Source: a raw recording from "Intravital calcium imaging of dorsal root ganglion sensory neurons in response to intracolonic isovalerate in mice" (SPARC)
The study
The authors image sensory neurons in the exposed L6 dorsal root ganglion of live, isoflurane-anaesthetised NaV1.8-GCaMP6s mice, male and female, to test whether isovalerate (200 μM) delivered into the colon through a rectal catheter changes their activity, and whether serotonin signalling is involved. One group gets isovalerate alone; a separate group gets alosetron, a 5-HT3 receptor antagonist, 10 minutes before it.

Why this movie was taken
It is one of many recordings collected to compare animals by treatment and sex; this mouse is in the alosetron plus isovalerate group. It was not chosen for what it shows and may be uneventful. Grey is GCaMP6s in NaV1.8 neurons (brighter when calcium rises). Single panel, confocal, 248 frames from 0 to about 251 s, about 1 s apart; 1.66 µm per pixel, so the field is about 850 µm wide. Lightly smoothed, gamma 0.7, one contrast for the whole movie, so brightness cannot be compared between movies. Movement is not corrected, so shifts in position or focus can change brightness. The enema time and the protocol step covered are not recorded.

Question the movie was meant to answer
Does calcium in the ganglion neurons change during the recording, in which cells and when, in a mouse of the alosetron plus isovalerate group?

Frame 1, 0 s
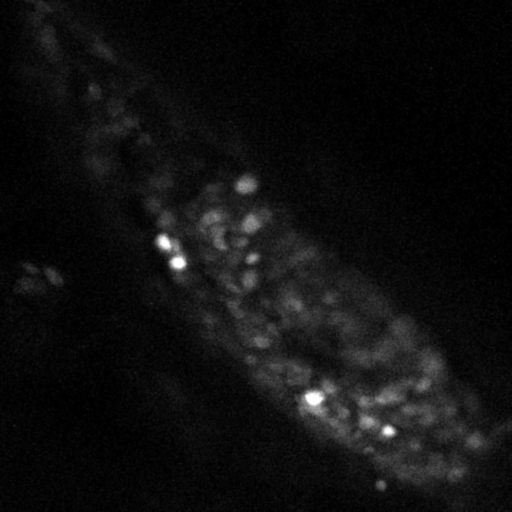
The L6 dorsal root ganglion holds the cell bodies of sensory neurons serving skin, muscle and pelvic organs, and only a minority of them send an axon to the colon; in mice, colorectal neurons are reported to be under 10% of the ganglion and scattered through it (PMC6513768). GCaMP6s is expressed in the NaV1.8 lineage, mostly nociceptors and other small to medium neurons. When spikes reach a soma, calcium enters through voltage-gated channels and the reporter brightens within about a second, then decays over seconds. In other work, isovalerate, a bacterial fatty acid, makes enterochromaffin cells release serotonin (PMC8552036), which excites nearby afferent endings through 5-HT3 receptors. Alosetron blocks those receptors, so this group tests how much of any response needs them. Whether drug or isovalerate is on board in this recording is unknown.

Most neurons look to be at rest: somata are packed along the ganglion with dim, fairly even GCaMP6s, separated by darker lanes that are probably axon bundles or out-of-focus tissue. Four somata, roughly 16–30 µm across, stand out: an adjacent pair on one margin of the ganglion and two separate cells in its wider part. They may be firing, but they could equally hold more reporter, have chronically high calcium from surgical injury, or simply lie in focus. Only change over time can separate these.

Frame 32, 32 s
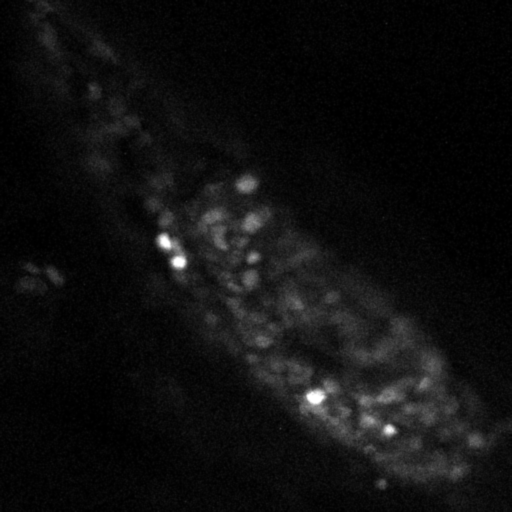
Two neurons fire, first together and then one alone, while the rest of the ganglion stays quiet. A small soma on the ganglion's margin rises within 2 s, peaks near 4 s at about five times its resting signal and is almost back by 10 s. A second soma, touching the brightest cell of the wider part, also peaks near 4 s, drops by 8 s, then fires more strongly from about 11 to 16 s and settles by 20 s. Their immediate neighbours hold steady, so a focus shift is unlikely; each cell probably fired short bursts, with calcium then pumped out and buffered over seconds.

The shared peak at 4 s could be common input or chance; one coincidence cannot decide. Such transients could be spontaneous firing, perhaps encouraged by surgical exposure, or input from skin, muscle or viscera. Nothing ties them to the colon.

The four somata that stood out earlier stay bright throughout. This favours high reporter content or chronically raised calcium over intermittent bursts, although steady firing, or changes hidden by display saturation, cannot be excluded.

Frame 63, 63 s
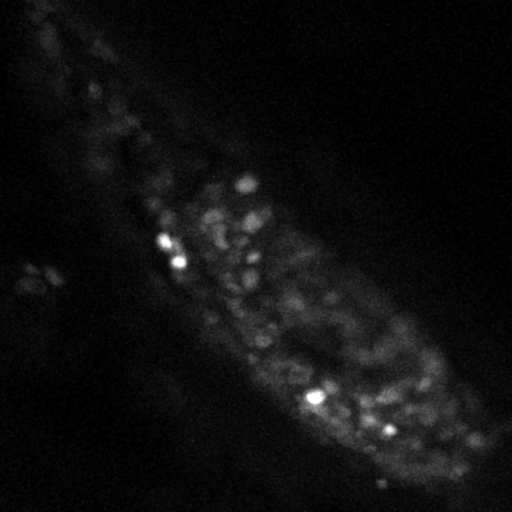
The soma touching the brightest cell of the wider part fires twice more, the same neuron that was active before. A modest rise at 39–42 s is cleared by about 45 s, and a larger one jumps up within a second near 53 s and is nearly gone by 58 s. Each fits a short burst of spikes followed by pumping and buffering. The dimmer neighbours keep their brightness and position, so a focus shift is an unlikely cause.

The gaps of roughly 24 and 12 s suggest irregular intermittent firing, perhaps spontaneous or injury-related discharge, or repeated input from its peripheral field. There are too few events to call a rhythm, and the cell's target is unknown.

Only one other cell stirs: a dim small soma deeper in the ganglion rises by about a third near 32–33 s and fades over a few seconds. The four persistently bright somata stay bright. The ganglion shows no coordinated response over this interval, but with the enema time unrecorded, that cannot be credited to alosetron.

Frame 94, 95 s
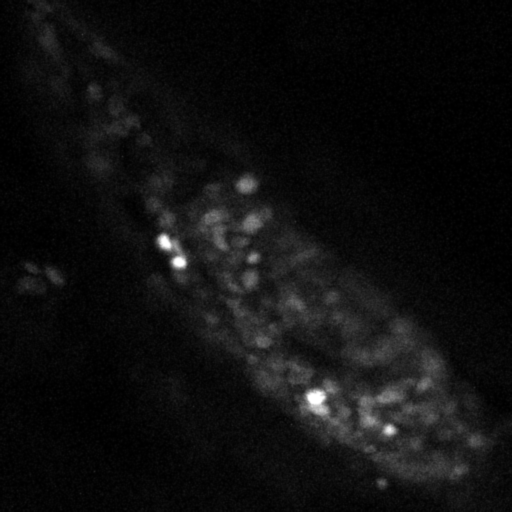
Several previously quiet neurons now become active within about ten seconds of each other. From about 85 s two small somata near the bright cell at the tip side light up, one with two peaks at 86 and 93 s. A soma beside the bright marginal pair, one far along the narrow end and one further down the same margin follow between 85 and 89 s, and another near the brightest cell is rising by 95 s. Each gains roughly 40–140% and decays over seconds while tissue around it stays nearly flat and shifts by well under a cell, so these are probably spike-driven calcium rises and not motion. The cells lie up to about 800 µm apart, which argues against one local spot of damage or pressure and for a shared drive, such as peripheral input, a protocol step or a body movement; none of these is recorded.

The neuron touching the brightest cell also speeds up. It fires at about 67–69 s, weakly at 79 s, then in separate bursts near 87–89 and 94 s, each partly or wholly cleared between. Its target, like that of the newly active cells, remains unknown, and most neurons stay at rest.

The four bright cells stay bright. The brightest is probably display-saturated and is a weak focus control; the dimmer neighbours are better evidence.

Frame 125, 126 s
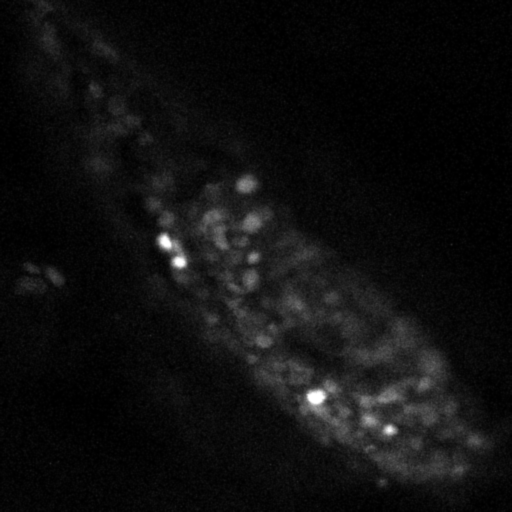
The spell of activity widens to at least seven more neurons before it subsides. A small soma on the margin, the same cell that flashed near 4 s, jumps again to over five times rest at 100–101 s and is nearly back by 105 s. A deep, blurred soma in the wider part peaks near 102 s, a larger one near 104–106 s, one at the wide end doubles by 109 s, two small cells nearer the middle blip at 107–108 s, and a dim soma tucked between the bright marginal pair stays raised from about 109 to 115 s. Surrounding tissue holds fairly steady, so focus is an unlikely cause.

The cells start one after another over many seconds, which looks unlike a single synchronous volley and more like a prolonged stimulus recruiting afferents with different thresholds or fields, or like loosely shared excitability. In other work clustered firing involves adjacent neurons activating together and was found in nerve-injured ganglia, not uninjured ones (PMC12140901), so this scattered, staggered pattern fits that poorly.

The repeatedly active neuron touching the brightest cell fires hardest in the same period, with bursts near 98–100, 105–107 and 109–111 s and a weak one near 117 s, then pauses from about 119 s. Its increase alongside the others supports a shared drive, but with enema time and targets unknown neither isovalerate nor alosetron can be implicated.

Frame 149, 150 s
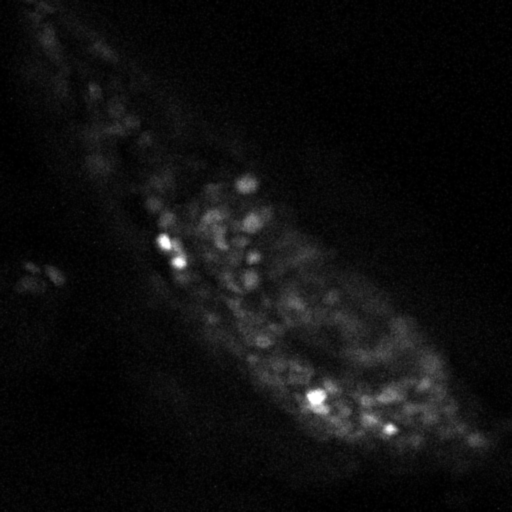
The repeatedly active neuron touching the brightest cell starts firing again after about 10 s of quiet. Its calcium climbs from about 129 s to paired peaks at 132 and 134 s, is near baseline at 138 s, is high again from 139 to 143 s, and returns to baseline at 146–149 s. Each load is largely cleared within about 4 s, pointing to short separate bursts. Their spacing, roughly 8–10 s as between some of its earlier bursts, hints at bursting paced by the cell's own membrane currents, or by a rhythmic peripheral input such as movement or contraction of its target. Two bursts are too few to establish a rhythm.

The other recently active neurons do not fire again, so whatever recruited them has passed or they have adapted, and this cell now discharges on its own. One small soma in the wider part brightens by about 40% at 128 s for a couple of seconds.

The ganglion's outer edge at the wide end fades, somata and background together. The outermost small soma has lost half its signal by 127 s, the edge by 134 s and the marginal soma that flashed before by 142 s. This inward-moving loss fits focus drift, tilt or something covering the tissue better than falling calcium, and activity there can no longer be judged.

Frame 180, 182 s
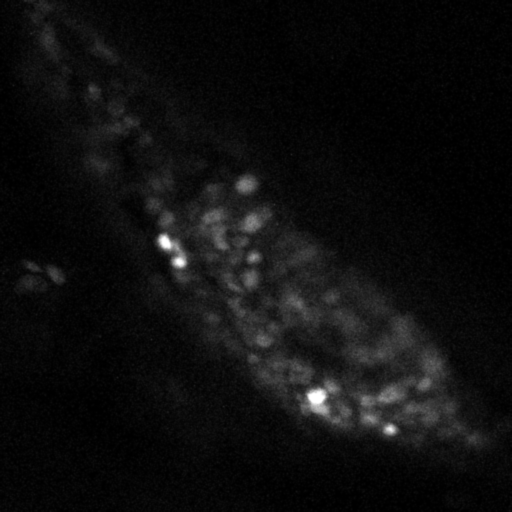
The same neuron touching the brightest cell continues its episode of firing and produces the strongest burst seen so far. From about 151 s its calcium stays raised with peaks near 151–154 and 157 s, reaches a strong peak near 161 s and is cleared by 165–170 s. It then climbs steeply from 171 s to a maximum near 175 s that outshines its earlier peaks, falls almost to baseline by 179 s, and fires again at once, peaking near 180 s before dropping by 182 s. The bursts come singly, in runs and in close pairs, with a quiet gap of several seconds between, so the regular 8–10 s pacing suggested earlier gains no support; irregular intrinsic bursting or fluctuating peripheral drive fits better.

A soma touching the other side of the brightest cell rises by about a quarter near 178 s, just when the bursting neuron is low, so spilled light from that neuron is unlikely; a few spikes in this cell are the likelier cause.

The small soma at the ganglion's tip dims, but the nearby margin and background dim with it, so loss of focus or something covering the tissue remains likelier than falling calcium. No second wave of recruitment appears, and the firing cell's target is unknown, which says nothing specific about isovalerate or alosetron.

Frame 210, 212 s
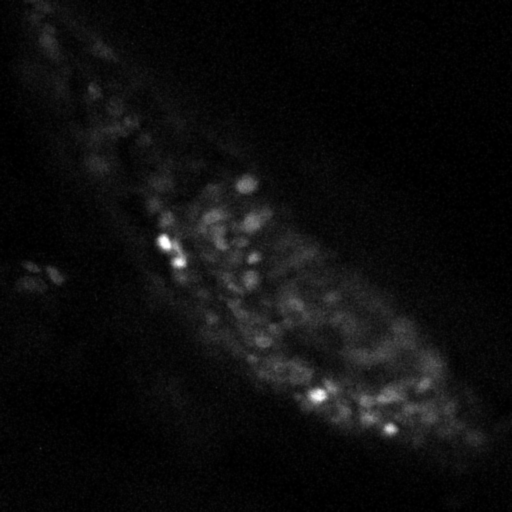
The repeatedly active neuron ends this episode with a rapid train of bursts, then goes quiet. Between about 184 and 199 s its calcium peaks near 185, 188, 190, 194 and 196–199 s and never settles to rest in between. The elevation is therefore summed from closely spaced bursts, with spikes arriving before the previous calcium load is cleared, and not from one slow decay. The last peaks are smaller, as if the discharge runs down or its drive weakens. From about 203 to 212 s no burst is seen.

At the same time its resting signal drops to less than half, and tissue and somata along the same margin fade from about 203 s, as the outer edge did before. The touching brightest soma also dims. A regional change of focus, or something covering the tissue, explains these together better than calcium falling in every cell, and it makes weak firing harder to see. The four bright somata no longer behave alike: in the marginal pair, the member nearer the wide end declines slowly while its partner holds.

The dim small soma that rose near 32 s rises again by about a third at 190 s and fades in a few seconds. No ganglion-wide response appears, and nothing separates an alosetron effect from absent colonic stimulation.

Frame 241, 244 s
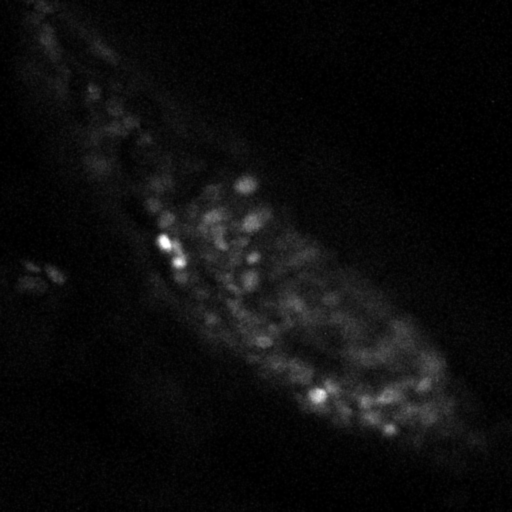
The repeatedly active neuron touching the brightest cell stays silent until about 229 s, its longest pause, and then fires again. Its calcium rises weakly near 230–231 s, about doubles near 235 s and reaches roughly two and a half times its resting signal near 242 s, each time fading within a few seconds. Because the margin is now dimmer, these bursts look small, but relative to rest the last one matches several earlier ones. The roughly 30 s silence was therefore a pause in intermittent discharge and not the end of it. Either its peripheral drive returned or its membrane re-entered a bursting state.

The bright soma nearest the ganglion's tip dims progressively, so it no longer belongs with the steadily bright cells. Tissue around the tip and along the adjoining margin also fades and blurs, while the bright pair farther away changes little, which favours a regional tilt or focus drift over falling calcium.

The small soma of the wider part that blipped at 128 s does so again at about 230 s. Activity in this interval is sparse and unsynchronised, dominated by one cell of unknown target; without the enema time, this quiet cannot be read as 5-HT3 block.

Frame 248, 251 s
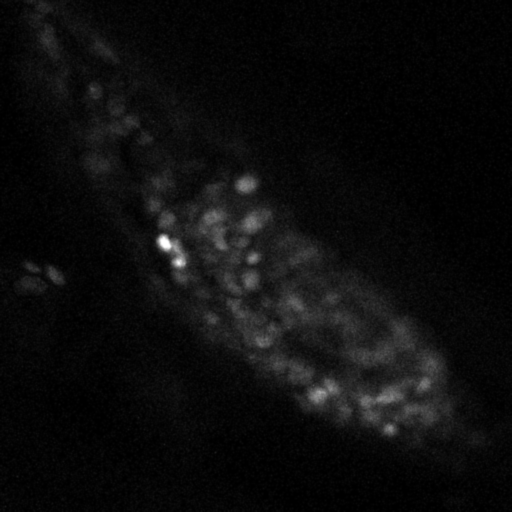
The brightest soma of the wider part loses about 40% of its signal over the last 7 s, while the touching neuron is quiet after its recent burst. This steepens a dimming that was already under way. The fall is gradual and runs in one direction, as calcium clearance after firing slows would produce, but the cell also lies on the margin where somata and background have been fading together, and its profile flattens while its centre stays brightest, as a soma slipping out of focus might. Tissue just around it loses less, so a real fall in calcium on top of the optical change cannot be excluded. Somata deeper in the ganglion hold their brightness. The earlier "persistently bright" label no longer fits this cell. Of the bright marginal pair, one member holds and the other dims slightly.

No other neuron shows a convincing transient. The recording ends as it began, with sparse activity, after one neuron had burst repeatedly through most of it and at least a dozen others had fired within a single half-minute between about 85 and 115 s. Without the enema time or the cells' targets, this cannot show whether alosetron blocked a colonic response, or whether that half-minute reflected the enema at all.

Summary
Spikes reaching a sensory neuron's soma open calcium channels. GCaMP6s then brightens, and fades over seconds as calcium is pumped out and buffered. Most NaV1.8-lineage neurons here stayed near rest throughout, but two patterns of activity stand out. One neuron, touching the brightest soma of the wider part, fired intermittently: bursts near 4, 12–15, 40, 53, 69 and 79 s, a dense spell from about 87 to 111 s, more from 129 s with its largest peak near 175 s, a rapid train at 184–199 s, about 30 s of silence, and smaller rises near 230, 235 and 242 s. Alongside its dense spell, at least a dozen other neurons, scattered from the narrow to the wide end, each showed one brief episode between about 85 and 115 s. Only one of them, a small marginal soma that also flashed at 4 s, was clearly active at any other time. Outside that window only three other cells showed small, brief rises.

Four somata began persistently bright. One of the marginal pair held; its partner dimmed slowly from about 125 s, the cell nearest the tip mainly late, and the brightest of the wider part from about 203 s and steeply at the end. From about 120 s the outer edge at the wide end faded together with its background, and the loss moved inward along that margin, so cells there became unreadable.

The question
The movie answers partly. Calcium does change: repeatedly in one neuron, and once, within about 30 s, in a scattered minority of at least a dozen others. Surrounding tissue stayed nearly flat and shifts were much smaller than a cell, which argues against focus or motion for these transients. This was a loose, staggered recruitment and not a synchronous response of the whole ganglion. The margin lost after about 120–140 s cannot be scored. The dimming of bright somata may be falling calcium but more likely reflects, at least partly, a regional optical change. Whether any change relates to isovalerate or alosetron is not answered: enema time, protocol step and peripheral targets are unknown. Similar spells of clustered transients appear in one recording from another alosetron plus isovalerate mouse and one from an isovalerate-only mouse, while other recordings lack a clear cluster, so the pattern alone does not mark a treatment.

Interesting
1. At least a dozen scattered neurons became active one after another between about 85 and 115 s, while the bursting neuron also sped up. A prolonged peripheral stimulus, possibly a protocol step such as filling the colon, could recruit afferents of different thresholds; a movement of the animal or a spontaneous change in excitability could too. I am confident of the clustering in time, not of its cause. Logged enema times with a saline control, and retrograde tracer from the colon, would test it.

2. One neuron alternated between burst episodes and silences of roughly 10 to 30 s. This could be ectopic bursting after surgical exposure or intermittent peripheral input. I am confident of the repeated transients, not of their origin or any rhythm. Blocking the nerve distal to the ganglion would separate these, as lidocaine on the nerve silenced peripherally driven firing in inflamed mice (PMC11017743).

3. A few somata stayed far brighter than the rest for minutes. High reporter content, sustained firing or injury-raised calcium could each explain it. Confidence in the persistence is high; in the cause, low. A co-expressed calcium-insensitive fluorophore, with injury-marker staining such as ATF3 afterwards, would help distinguish these and show whether the later dimming was calcium or focus.

